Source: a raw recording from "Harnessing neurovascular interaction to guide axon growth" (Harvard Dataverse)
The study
The authors grow human brain microvessels in a collagen/hyaluronan hydrogel inside a microfluidic device, with or without interstitial flow, for work on spinal cord repair. No neurons or axons are described in this assay.

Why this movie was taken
It is one of many fields recorded for a barrier assay, in which 4-kDa FITC-dextran is perfused through the gel, outside the vessels, with or without thrombin. The file name indicates static culture (read as grown without flow) and names no thrombin; culture is day 5 per the paper. Cells are live unlabelled hCMEC/D3 endothelial cells and GFP pericytes. One confocal plane is shown; grey is 488 nm fluorescence, combining GFP (bright cells) and dextran (diffuse). Dye-excluding cells or lumens look dark; a field need not contain a lumen. 0.82 µm/pixel; 72 frames, 60 s apart: frames 1-60 are 0-59 min, and after a pause frames 61-72 are 65.4-76.4 min. Perfusion onset and pump rate are unrecorded. The movie is smoothed, shown at one fixed contrast (gamma 0.7) and not registered, so gel or focus drift can shift cells or take them out of the plane. Abrupt view changes at frames 62 and 63 are artefacts (inferred sample or focus shift).

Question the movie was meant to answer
How does dextran fluorescence inside any vessel lumen compare with that in the surrounding gel over time?

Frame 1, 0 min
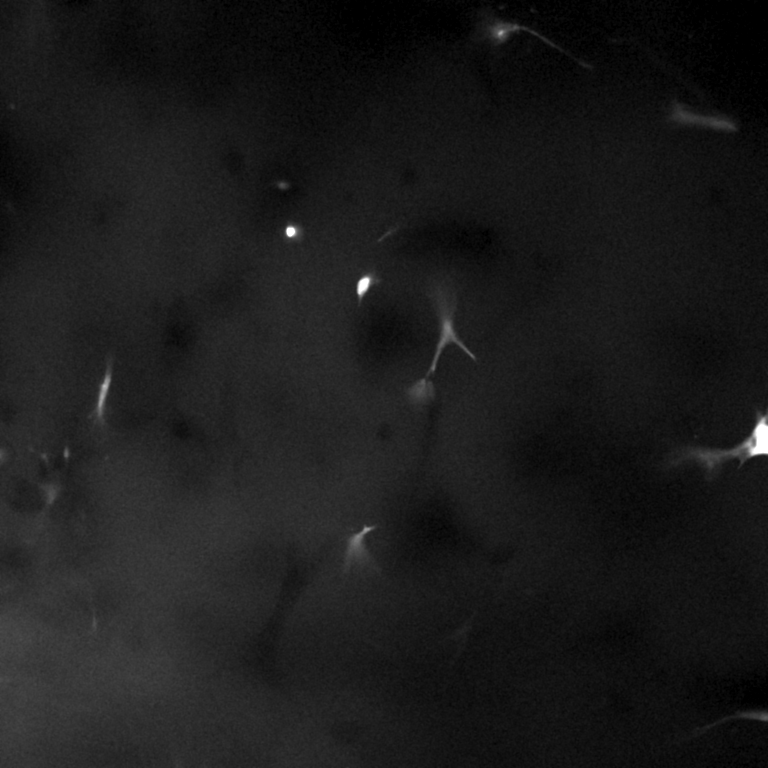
This gel is a small model of the brain microvessel wall. Unlabelled hCMEC/D3 endothelial cells assemble into cords and, where they succeed, hollow tubes, while GFP pericytes settle in the matrix or against them. In brain capillaries, tight junctions between endothelial cells restrict the passage of small hydrophilic molecules, and pericytes help maintain that seal. Here 4-kDa dextran, small enough to diffuse readily through hydrated collagen/hyaluronan, is supplied from outside, so a sealed lumen should stay darker than the gel around it and a leaky one should fill.

At the start, the pericytes are sparse and mostly well spread: one is branched into a Y, and others are spindles or carry a long thin process, as expected of cells pulling on and probing a fibrous matrix. Two compact, very bright cells are rounded, perhaps poorly attached or dying. The gel already shows a weak haze, stronger toward the lower left, which suggests dextran arriving from that side, although uneven background could contribute. Within it, an elongated dark band and several rounded dark patches, one beside the branched pericyte, are probably endothelial cells or cords excluding dye. None shows a clear wall around an open space, so no lumen can yet be identified.

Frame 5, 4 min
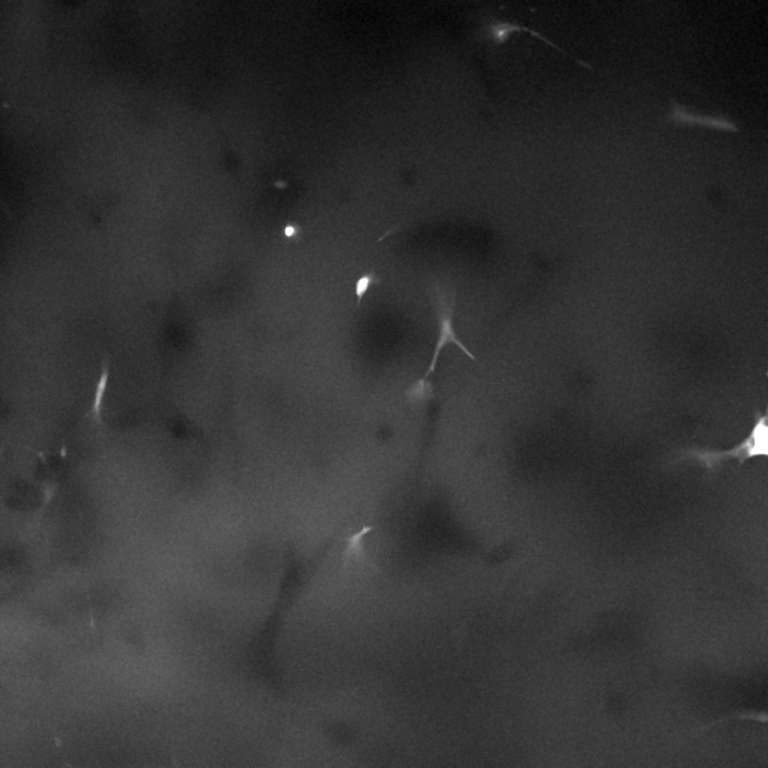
Dextran is now loading the matrix. The haze rises steadily each minute across most of the gel, including the lower right region that was nearly dark at first, while the upper right corner lags. This rise supports the earlier reading that the haze is largely arriving dye rather than fixed background. A 4-kDa dextran, with a diffusion coefficient near 150 µm²/s in water [PMC3821608], can spread a couple of hundred micrometres through a loose, hydrated gel in four minutes, so diffusion could account for much of this, though perfusion may add to it.

As the gel fills, the cells that exclude dye stand out by contrast. A thin dark strand is now clearer between the branched pericyte and the dark patch below it, and the oblique band reaches toward the fan-shaped pericyte, suggesting endothelial cords with pericytes nearby. The arched body and rounded patch brighten too, by roughly half to two-thirds as much as the gel beside them, as out-of-focus dye above and below could explain. Without a visible wall, their darkness may mean intact cells rather than a sealed lumen.

The pericytes hold their shapes. Cells near the left edge have already shifted outward together by nearly 3 µm, while those elsewhere moved about 1 µm or less, so the gel itself may be yielding slightly.

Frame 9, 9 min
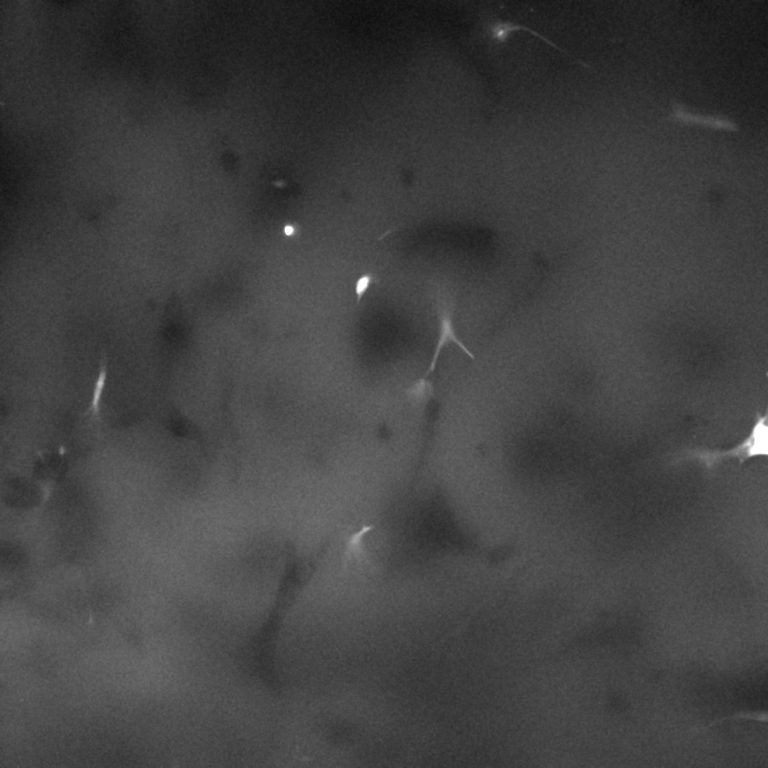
Dextran keeps entering the gel and is evening out within it. The matrix to the right of the branched pericyte, dim at 4 min, brightens steadily each minute, while the already bright lower left gains less, so the side-to-side gradient flattens. That fits dye spreading down its concentration gradient, with any contribution from pumping unresolved. The upper margin still lags, perhaps because dye arrives there late or because illumination is weaker.

The brighter matrix reveals more excluded volume: a faint oblique strand now runs from a small dark patch down toward the branched pericyte. It probably was already there, an endothelial process or thin cord, since five minutes of growth would hardly produce it. The arched dark body above that pericyte now contrasts more sharply with its surroundings. Its interior is not catching up with the gel, as intact cells or a sealed space would both predict; still no wall separates these readings. The pericytes keep their shapes, with no visible retraction.

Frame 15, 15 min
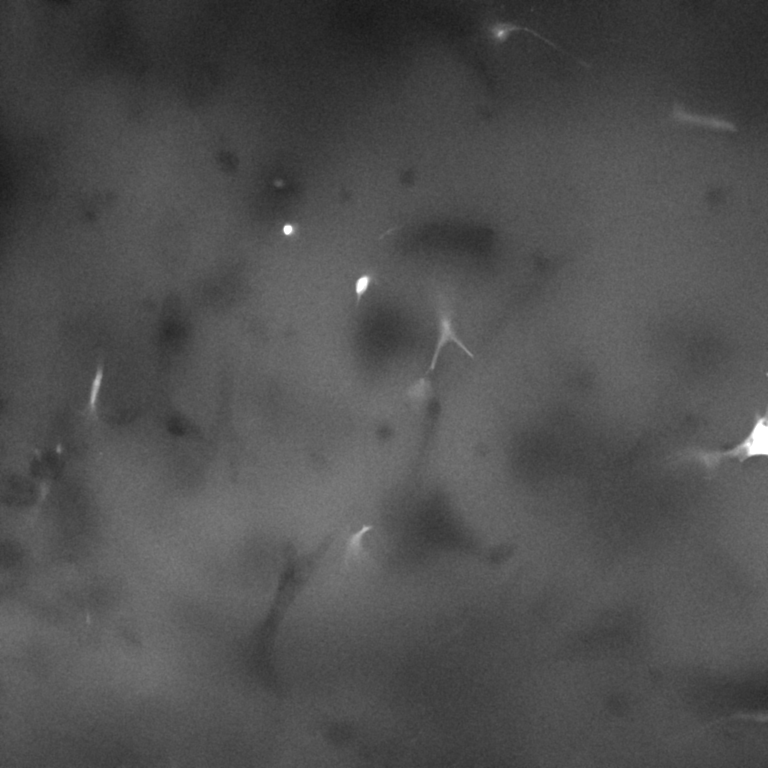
Dextran is still accumulating, and the source has not yet come to equilibrium with the gel: the matrix right of the branched pericyte is over 40% brighter than at the last note, in steps that are getting smaller. The matrix to its left gains less, about 25%, so the difference is narrowing, though the right is still clearly the dimmer side. Such smooth filling fits dye spreading through an open, porous matrix rather than along a discrete channel. The upper margin has gained some signal but remains dimmest, so late arrival and weaker illumination both stay possible.

The arched body and the rounded patch beside the branched pericyte remain clearly darker than the gel. Both brighten somewhat, but this cannot be read as leakage, because out-of-focus dye would do the same and neither shows a wall around a lumen.

The pericytes keep their spread shapes. Thin processes, such as the long one near the upper margin, look fainter. Brighter dye around them lowers their contrast, but the process's own signal above its surroundings also declines, so it may be slipping slowly out of the optical plane or bleaching. The left-hand spindle shifts a few micrometres along with neighbouring cells, pointing to slight gel displacement rather than migration.

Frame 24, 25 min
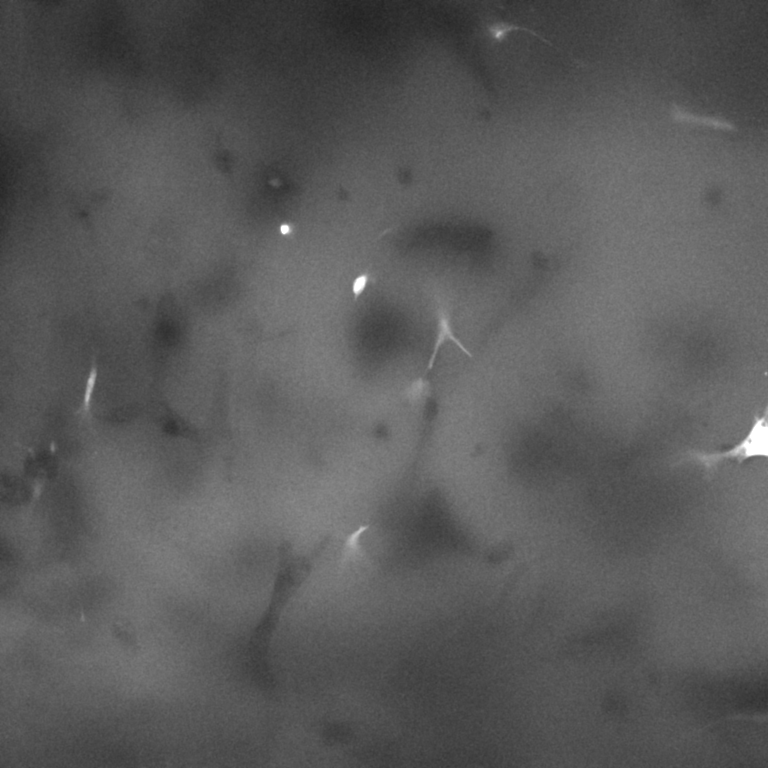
Dextran is still loading the matrix, but more slowly. The gel right of the branched pericyte gains about a quarter in nine minutes and the gel to its left 13-20%, so the two sides converge although the right stays somewhat dimmer. That is as expected when the driving gradient shrinks. The upper margin is still dimmest, but in proportion it is rising fastest, by over 40%, so dye is evidently still arriving there.

The arched body and rounded patch stay darker than the filled gel, so they still exclude dye, but neither shows a wall around a lumen, so barrier function remains untested here. The oblique strand near the branched pericyte and a thin one entering from the upper margin stand out better, probably existing endothelial processes revealed by dye or a slight focus change.

Cells at the left edge shift outward together by nearly 5 µm while those at the right hardly move, suggesting that the soft gel is deforming rather than cells migrating. The upper pericyte's long process is visible over a shorter length, but a faint trace remains farther out beyond a gap. That pattern fits a process leaving the optical plane better than retraction from the tip.

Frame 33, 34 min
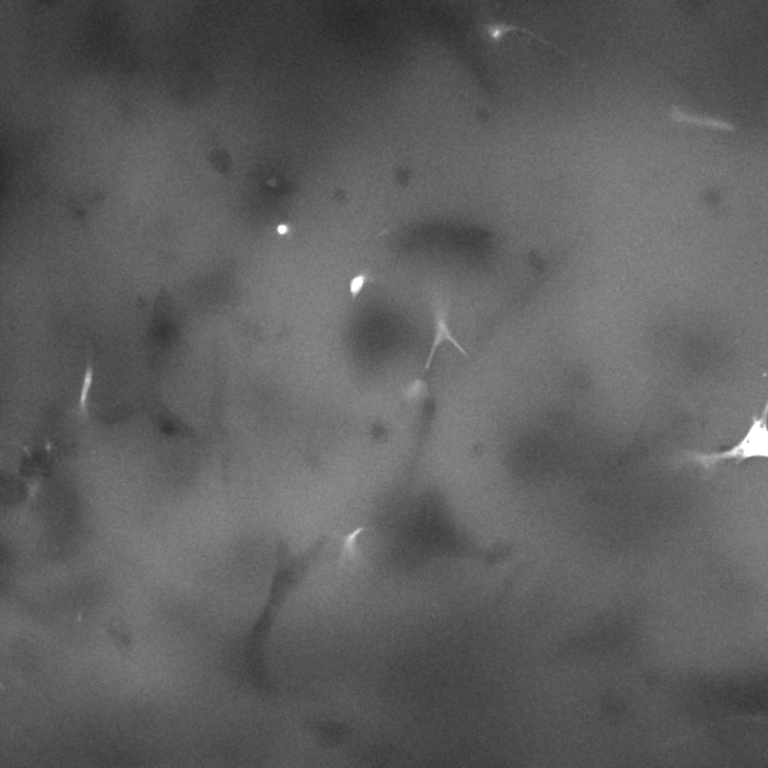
Dextran loading is slowing but not finished in this plane: over nine minutes the matrix right of the branched pericyte gains another 11-12% and the left about 6-9%. The upper margin is still the dimmest region, yet it rises fastest in proportion, by 17-18%. Late arrival of dye therefore accounts for part of its lag, and uneven illumination or dye-excluding material out of plane may account for the rest.

The arched body and rounded patch keep nearly the same brightness relative to the gel. Their persistent darkness fits intact cells or an enclosed space, but with no wall resolved it still gives no measure of barrier function.

The upper pericyte's long process is fainter again along much of its length, while its cell body is brighter. Such opposite changes within one cell fit the optical plane moving from process to body, although retraction cannot be excluded. The oblique strand near the branched pericyte can be traced beyond its small dark patch, probably because of the same small change of plane. Cells at the left edge again shift outward together by about 3 µm, central ones by about 2 µm and right-hand ones least, so the gel is still slowly deforming.

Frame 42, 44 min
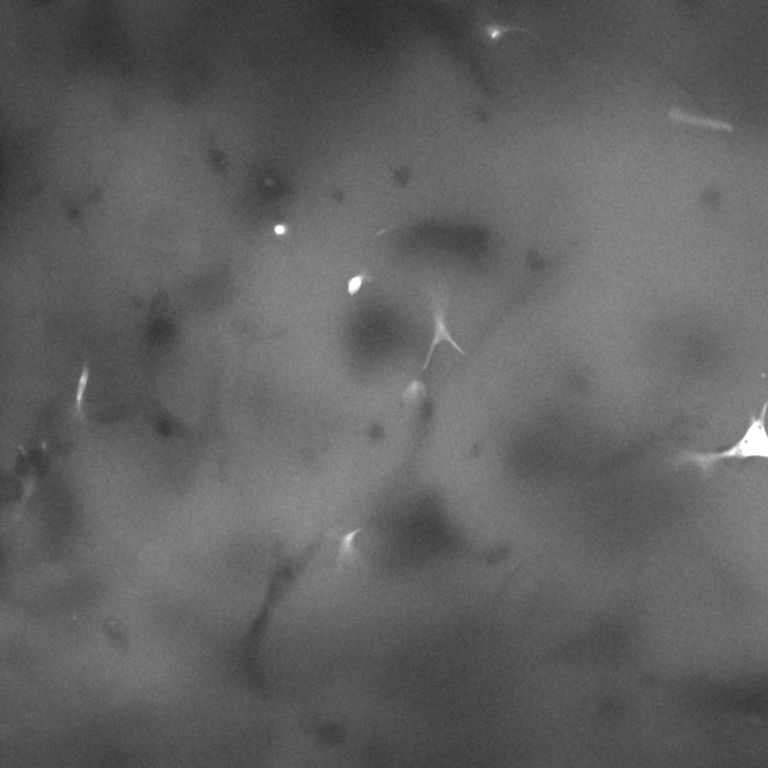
Dextran is approaching a plateau, at different rates in different parts of the gel. The matrix left of the branched pericyte gains only about 1-4% in nine minutes and the right about 4-6%, while the upper margin still gains 7-10%. The region farthest behind is the one still filling, which supports late arrival there, although its low level may also reflect illumination or tissue above or below.

The arched body and rounded patch remain darker than the gel, at about the same fraction of its brightness as at the last note. A slow leak into an enclosed space should narrow that contrast once the outside stops rising; no clear narrowing is evident, but solid, intact cells would look the same and no wall is resolved.

The plane is slipping through the cells. The small GFP body below the branched pericyte sharpens to about half its former area, the fan-shaped pericyte looks crisper, and the upper pericyte's long process fades further at its far end. Structures coming into focus while others leave fit axial drift or tilt better than growth or retraction. Left-edge cells move outward another 3-4 µm, again more than central or right-hand ones, so the gel is still creeping.

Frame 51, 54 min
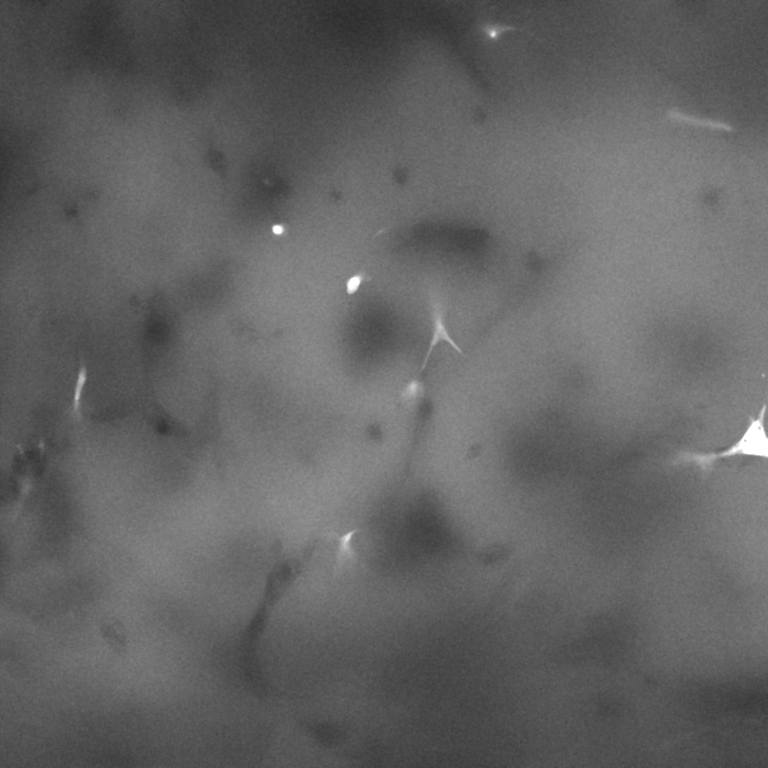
Dextran is close to its plateau but still creeping up: the gel right of the branched pericyte gains about 4% in nine minutes, the left 2-4% and the upper margin about 5%, so a little net dye is probably still entering this plane.

The arched body and rounded patch stay about as dark relative to the gel as at the last note. Free 4-kDa dextran would cross tens of micrometres of open fluid within seconds to a minute or so, so neither is likely to be a space freely open to the gel. The rounded patch is 50-60 µm across, but its soft edge shows it is out of focus, and blur widens it. A cell cluster, one large spread cell or an enclosed space would all fit, so barrier function remains undetermined.

The pericytes show no migration of their own. The upper pericyte's process and the lower arm of the branched pericyte are fainter toward their far ends, while both cell bodies and the small GFP body below the branched cell are brighter, again fitting axial drift. Left-edge cells move outward together by about 2 µm, central ones by 1-2 µm and right-hand ones hardly at all, so the gel still creeps, perhaps more slowly.

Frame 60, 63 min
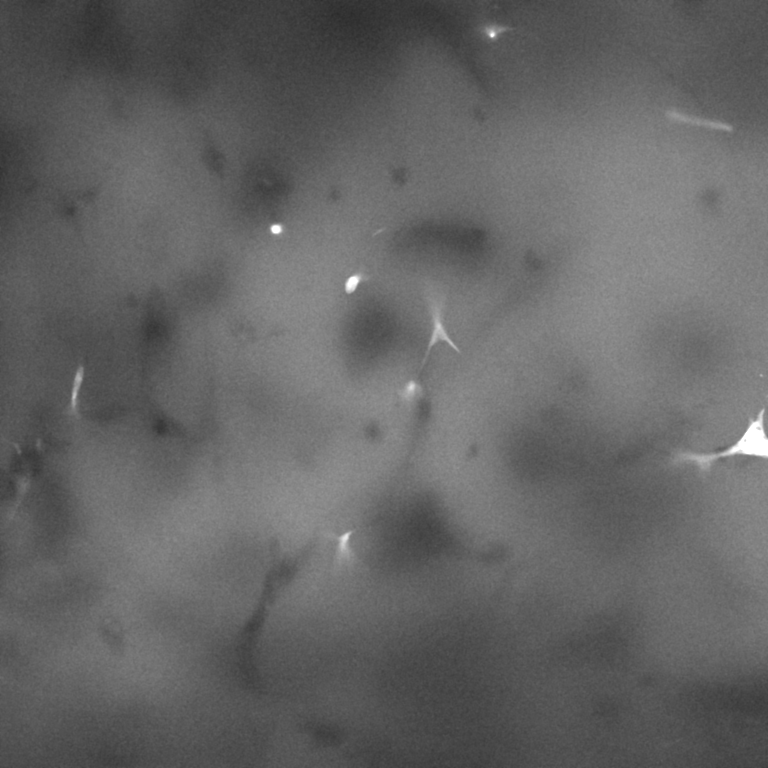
Dextran is at or very near its plateau in the left and lower gel, which change by about 1-2%, while the right gains about 3% and the upper margin 4-5%. The late-filling side is thus still catching up slightly. The arched body and rounded patch remain much darker than the gel. Their brightness relative to it creeps up by only 1-2%, while other dark bodies keep or deepen their contrast, so a change of plane explains this as well as leakage. A tight barrier, a very slow leak or solid cells would all fit, and no wall is resolved around either structure.

The clearest cellular change is in the branched pericyte: its lower arm, nearly 40 µm long at the start, fades to a faint thread. Over the same minutes the cell's body and opposite, upper arm brighten, and the small GFP body beyond the arm's tip sharpens. The cell probably lies obliquely and the optical plane is moving up along it, though withdrawal of the arm cannot be excluded. The upper pericyte's long process is now reduced to a short stub, in the same sense. Left-edge cells shift outward together by 2-3 µm and central ones by 1-2 µm; right-hand ones move least, so the soft gel still creeps.

By the recorded one-minute spacing this frame is at 59 min, just before the pause, and nine minutes after the last note.

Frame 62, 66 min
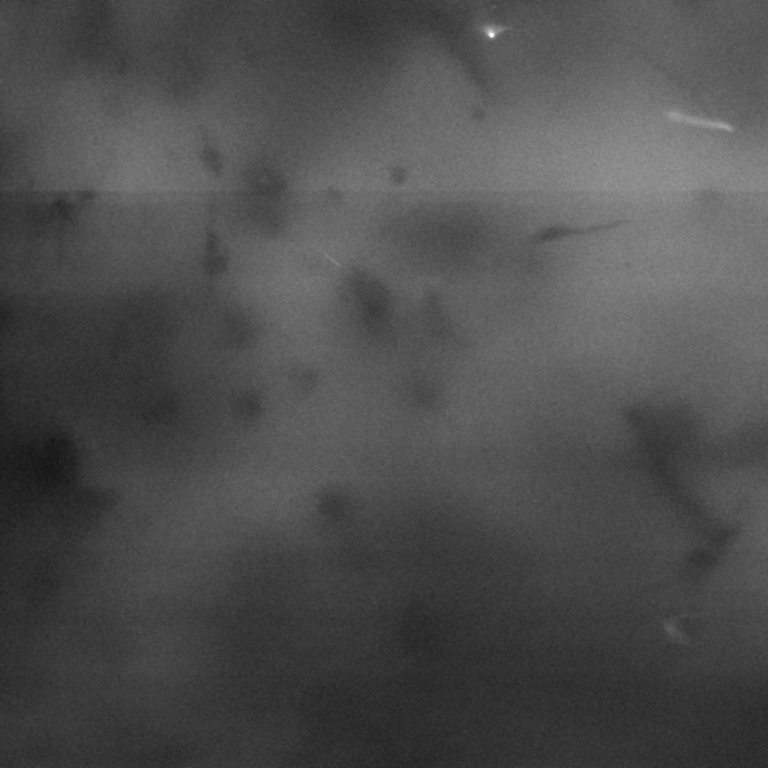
The cells have not remodelled in this minute: the gel or focus shifted, probably in depth, partway through the scan. The upper pericyte and the rod-like GFP process, scanned first, stay put, while the branched, fan-shaped and right-hand pericytes and the two compact bright cells below all vanish together. Simultaneous death or retraction would not stop at one scan line. The lower gel's dimness likewise probably reflects a different plane, not dextran washing out.

Before the shift, the first frame after the six-minute pause showed the gel brighter than the last frame before it, by about 6% right of the branched pericyte, 3-4% left of it and 6-8% near the upper margin. Dye entering during the pause can explain part of this; recovery from bleaching or a small focus change may add to it.

The new plane shows other dye-excluding cells: a slender spindle with a tapering process about 80 µm long in all, probably one endothelial cell, and a curved band on the right, probably a cord, with a faint GFP cell below it. A darker, narrower body lies near the former rounded patch, and a softer shadow near the arched body. If the shift was mainly axial, both may extend through depth, as cords or cell clusters would. No wall encloses a lumen, and brightness here cannot be compared with earlier frames to judge leakage.

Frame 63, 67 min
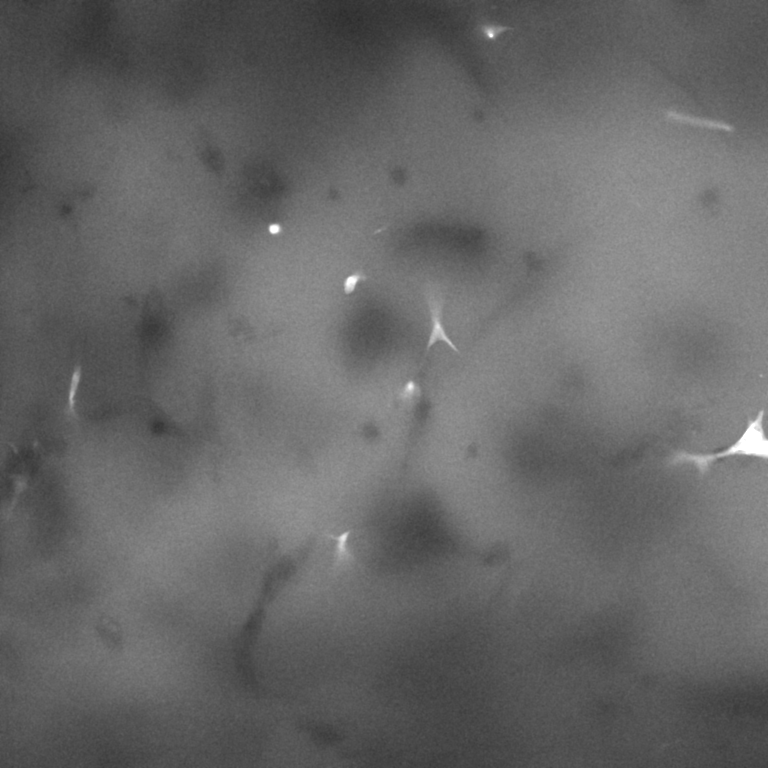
The cells and gel have returned to the earlier view within a minute. The fan-shaped, left-hand and right-hand pericytes are back, as are the compact bright cells, so none was lost. The branched pericyte is back with its upper and right arms and a short lower stub, as it looked just before the shift. Cells could not retract and rebuild such shapes that fast, which strongly supports a passing shift in sample or focus.

The lower gel is bright again too, to within about 2% of its level just before the shift. Dextran took tens of minutes to load this matrix, so washout and complete refilling within one minute is implausible; the supply probably stayed near balance throughout.

The slender spindle and curved right-hand cord are no longer seen and presumably remain in the other plane. The arched body and rounded patch are again distinctly darker than the gel. Each overlaps or lies close to a shadow in the displaced plane, so they may extend through depth, as cords or clusters would. Neither shows a wall around an open space, so this field still gives no lumen in which to measure barrier function.

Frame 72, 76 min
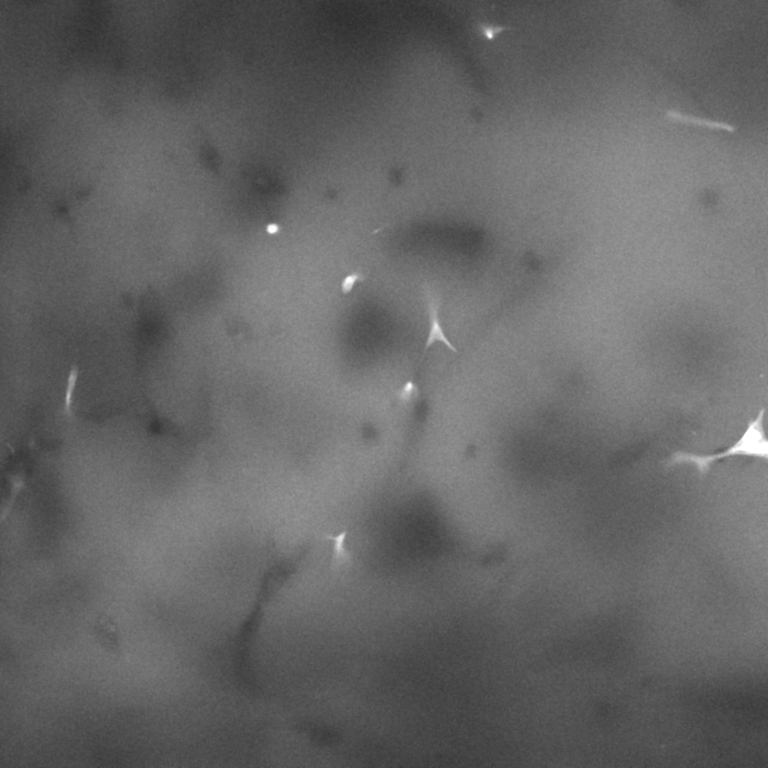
Dextran stays at its plateau to the end: the gel on both sides of the branched pericyte changes by no more than about 2% over nine minutes, if anything downward, so the matrix is probably near balance with its supply. The arched body and rounded patch keep their contrast, with no sign of progressive filling. Intact cell clusters or a tightly enclosed space would both fit, and with no wall resolved around either, this field leaves the lumen-to-gel comparison unanswered.

The pericyte bodies stay in place in the gel after the passing displacement, with no rounding up that would suggest injury. The branched pericyte's lower arm remains a stub of less than 20 µm, while its body continues to brighten, and the small GFP body beyond it sharpens slightly more. Continued axial drift explains these together, though withdrawal of the arm is not excluded. The left-hand spindle and its neighbours drift outward together by nearly 3 µm, the fan-shaped pericyte by 2-3 µm and the branched one by 1-2 µm, while right-hand cells barely move. This graded drift again fits gel deformation, which continues at about 0.3 µm/min at the left edge, slower than the roughly 0.5 µm/min of the first 25 minutes but not stopping.

